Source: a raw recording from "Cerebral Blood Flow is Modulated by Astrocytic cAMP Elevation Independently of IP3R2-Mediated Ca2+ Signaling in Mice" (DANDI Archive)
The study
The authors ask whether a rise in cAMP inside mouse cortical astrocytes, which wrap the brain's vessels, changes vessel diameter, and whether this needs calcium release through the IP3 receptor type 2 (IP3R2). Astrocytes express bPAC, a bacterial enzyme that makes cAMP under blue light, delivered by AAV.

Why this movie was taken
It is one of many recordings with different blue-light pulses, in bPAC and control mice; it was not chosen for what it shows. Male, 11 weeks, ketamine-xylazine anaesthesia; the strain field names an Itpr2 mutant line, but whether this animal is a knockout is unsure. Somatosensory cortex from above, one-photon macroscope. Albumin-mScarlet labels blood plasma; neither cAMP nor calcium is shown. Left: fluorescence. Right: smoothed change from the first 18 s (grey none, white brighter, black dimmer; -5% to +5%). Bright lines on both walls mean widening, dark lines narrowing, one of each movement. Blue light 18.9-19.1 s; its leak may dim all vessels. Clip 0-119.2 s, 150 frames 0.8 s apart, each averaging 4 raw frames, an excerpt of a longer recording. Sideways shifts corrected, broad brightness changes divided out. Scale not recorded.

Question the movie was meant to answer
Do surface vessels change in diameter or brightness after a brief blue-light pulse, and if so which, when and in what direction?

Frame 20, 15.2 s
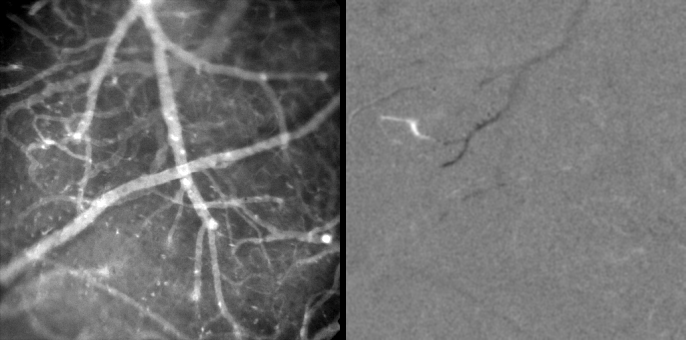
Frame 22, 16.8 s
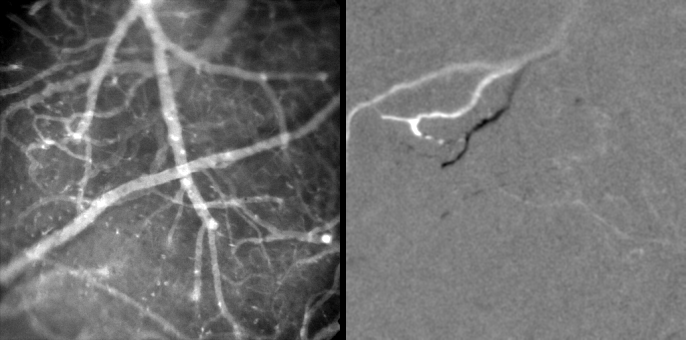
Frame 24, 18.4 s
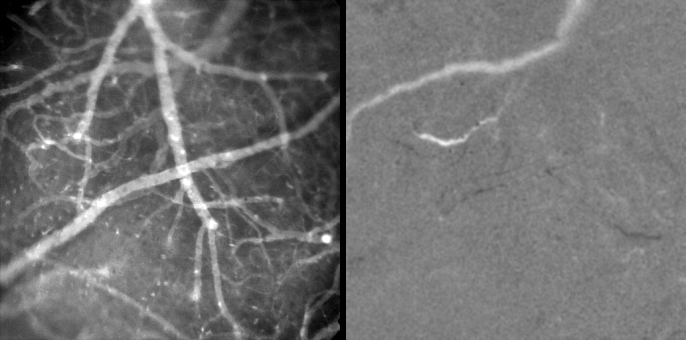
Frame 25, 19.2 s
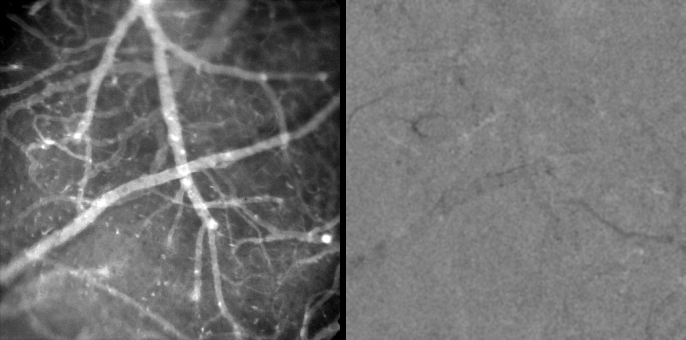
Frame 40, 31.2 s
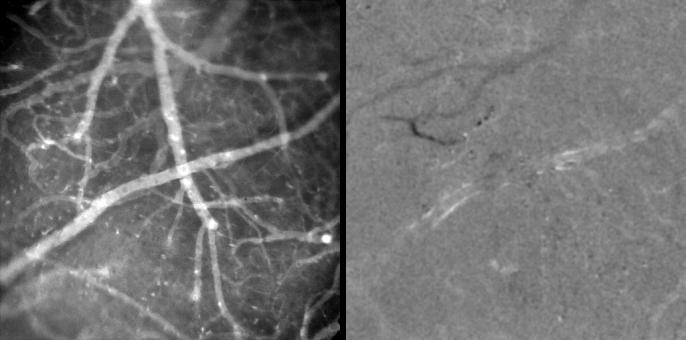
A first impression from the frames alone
Plasma-rich packets seem to switch drainage route after 16.8 s, while red-cell-rich packets still darken both routes. Seen: at 16.8 s the plasma packet brightens the upper route strongly and the arched link only as beads; by 18.4 s the link is filled. In the later bright events shown (37.6, 54.4, 81.6, 88.0, 96.8, 117.6-119.2 s) the arched link brightens and the upper route stays near baseline. Dark phases (13.6, 44.0, 77.6 s) still reach the upper route. Established: red cells and plasma split unevenly at bifurcations. Inference: the flow split at this fork changed, or plasma is skimmed into the link. My notes treated these as one vessel and missed the asymmetry. The link was already favoured at 18.4 s, just before the light, so light need not be the cause.

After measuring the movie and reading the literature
One two-second stall diverts plasma at a fork
At a small fork of vessels on one mouse's brain surface, one of 17 plasma-rich surges stalled in the lower branch for about two seconds and left by the other branch, starting about 3.7 s before the light pulse; the usual sharing was the same before and after, so there was no lasting switch.

First, the limits: this is one fork in one animal, one event in 17 surges, with no velocity, pressure or single-cell data. The cause of the event is untested, and the one dose-response test of the preferred mechanism did not hold.

The vessel forks into an upper arm, running to a broad collecting vessel, and a lower link joining a neighbouring vessel. Only plasma is labelled, so blood with fewer red cells looks bright and cell-rich blood dark (established).

The first reader saw plasma in the upper arm at 16.8 s and mainly in the link later, and inferred a switch. The picture at 16.8 s is real; the switch is not. The link was already favoured at 0.8-2.4 s. The upper arm's share of trunk fluctuations was 0.50 before the event and 0.47, 0.56 and 0.46 afterwards. Bright and dark phases share similarly. The second recording of the fork shows the same default, with a slightly lower slope early on (0.39 versus 0.47-0.49). The right-hand panel misled because its reference contains the odd event.

The exception needs explaining. From 15.2 to 17.6 s plasma entered the first part of the link and stopped. Beads there shifted only 2 px, towards the fork, between two frames. The upper arm overfilled by up to 14 SD, the link middle was underfilled by up to 8 SD, and the neighbour below the junction was 10 SD too dim. The link then filled at 18.4 s. A joint detector finds these frames alone in 300 frames of two recordings. Seen: near-standing beads and complementary filling. Inferred: flow in the link nearly ceased and its blood left by the upper arm. It began before the light, so light did not cause it.

Averaging four raw frames could not make fast flow look like this: simulated beads moving 11 px per frame keep 19% of their contrast. Excerpting limits the count of events, and 0.8 s frames hide the order of change between neighbour and trunk. Drift and scaling do not explain opposite changes in adjacent vessels.

Two causes remain. A brief cell plug in the link fits the rarity and rapid release. A cell-rich surge in the neighbour, opposing the link's small driving pressure, fits the trunk-neighbour opposition (r -0.91, -0.95), but the relation of surge size to delay is not significant in either recording. I give the plug 40% and the pressure account 30%.

Brief spontaneous stalls with suspected redistribution (PMC12340613) and unequal partition at forks (PMC6750893) are known in cortex. The source paper was unavailable; its record is silent. What is left is a clear single example of known behaviour.

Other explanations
1. Lasting switch after 16.8 s (first reader): under 3%; slopes before and after agree.
2. Blue light or astrocyte cAMP: under 3%; the event starts about 3.7 s before light and has largely recovered by 18.4 s.
3. Transient plug (white cell or red-cell cluster) in the link: about 40%, at least as likely as the pressure account. Explains stall, diversion, rapid release and rarity (1 of 17). Against: does not itself explain dimming of the neighbour upstream of the junction, and backward creep is not expected. No cell is resolved; no test possible at 5 Hz averages.
4. Active narrowing of link or junction: about 12%. Fitted half-height width of the link middle is 6.5-6.75 px in frames 21-22 against median 6.75 (SD 0.31), and 5.5 px at 24-40 px against 5.5 (SD 0.26); somewhat low in frames 23-24 (6.5 and 6.0; 5.0 and 5.25), while the link refills. This blurred width cannot exclude small or very local narrowing.
5. Artefact (drift, focus, splice, scaling): about 3%. Adjacent vessels change in opposite directions, drift is 0.05 px, both panels agree. Clipping affects 16% of one near-link segment, excluded.
6. Averaging or aliasing making fast flow look still: about 4%. Simulated beads at 13 px spacing keep 96% of contrast at -2 px per frame but 19% at +11 px, the motion that would alias to -2 px.
The remaining ~15% covers mixtures and causes outside the field of view.

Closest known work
Nearest: PMC12340613 (opened by keyword passages): spontaneous brief stalls of cortical capillaries in mice, most lasting a single time point, with occasional flux increase elsewhere attributed to redistribution. Same: short spontaneous stall and possible diversion. Differs: oxygen probe and 0.1-0.2 Hz sampling, no simultaneous filling of all limbs of a fork.
PMC6750893 (opened by keyword passages): unequal red-cell partition and negatively correlated outflow velocities at cortical capillary bifurcations. Same: basis of default unequal and opposed signals. Differs: time-averaged analysis, vessels measured one at a time, no stall.
PMC8962364, PMC13334891, PMC13681361 (abstracts only): capillary stalling in disease, including leukocyte interaction. PMC6941945, PMC7571285, PMC11480766 (abstracts only): phase separation and lingering in artificial networks.
What is left as new: one example in which all limbs of a linked fork are seen at once during a stall. Searches for flow reversal and network switching gave no direct match in the results read; keyword search of open papers is not exhaustive.

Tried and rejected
Withdrawn after checking: a claimed partial repeat at 25.6-26.4 s in the second recording and at 117.6-118.4 s here. Their residuals (3.6-4.6 SD) do not meet the joint criterion; they fit a front still travelling through the link.
Weakened: surge size versus link lag, not significant per recording or without the two largest events. No relation of summed upper share to surge size.
Apparent change against the no-switch reading: summed upper share in the second recording was 0.15 and 0.12 in two pre-light surges but 0.50-0.60 later. It is mostly an offset: baseline intercept -1.2 early versus +0.4 to +0.7 later, slope 0.39 (SE 0.05) versus 0.47-0.49 (SE 0.03-0.04); a small early difference there is not excluded.
Right-panel traces replaced by the left panel. No dominant period of the trunk. A slow bright streak at the right end of the link after ~70 s is not tied to packets and was excluded.

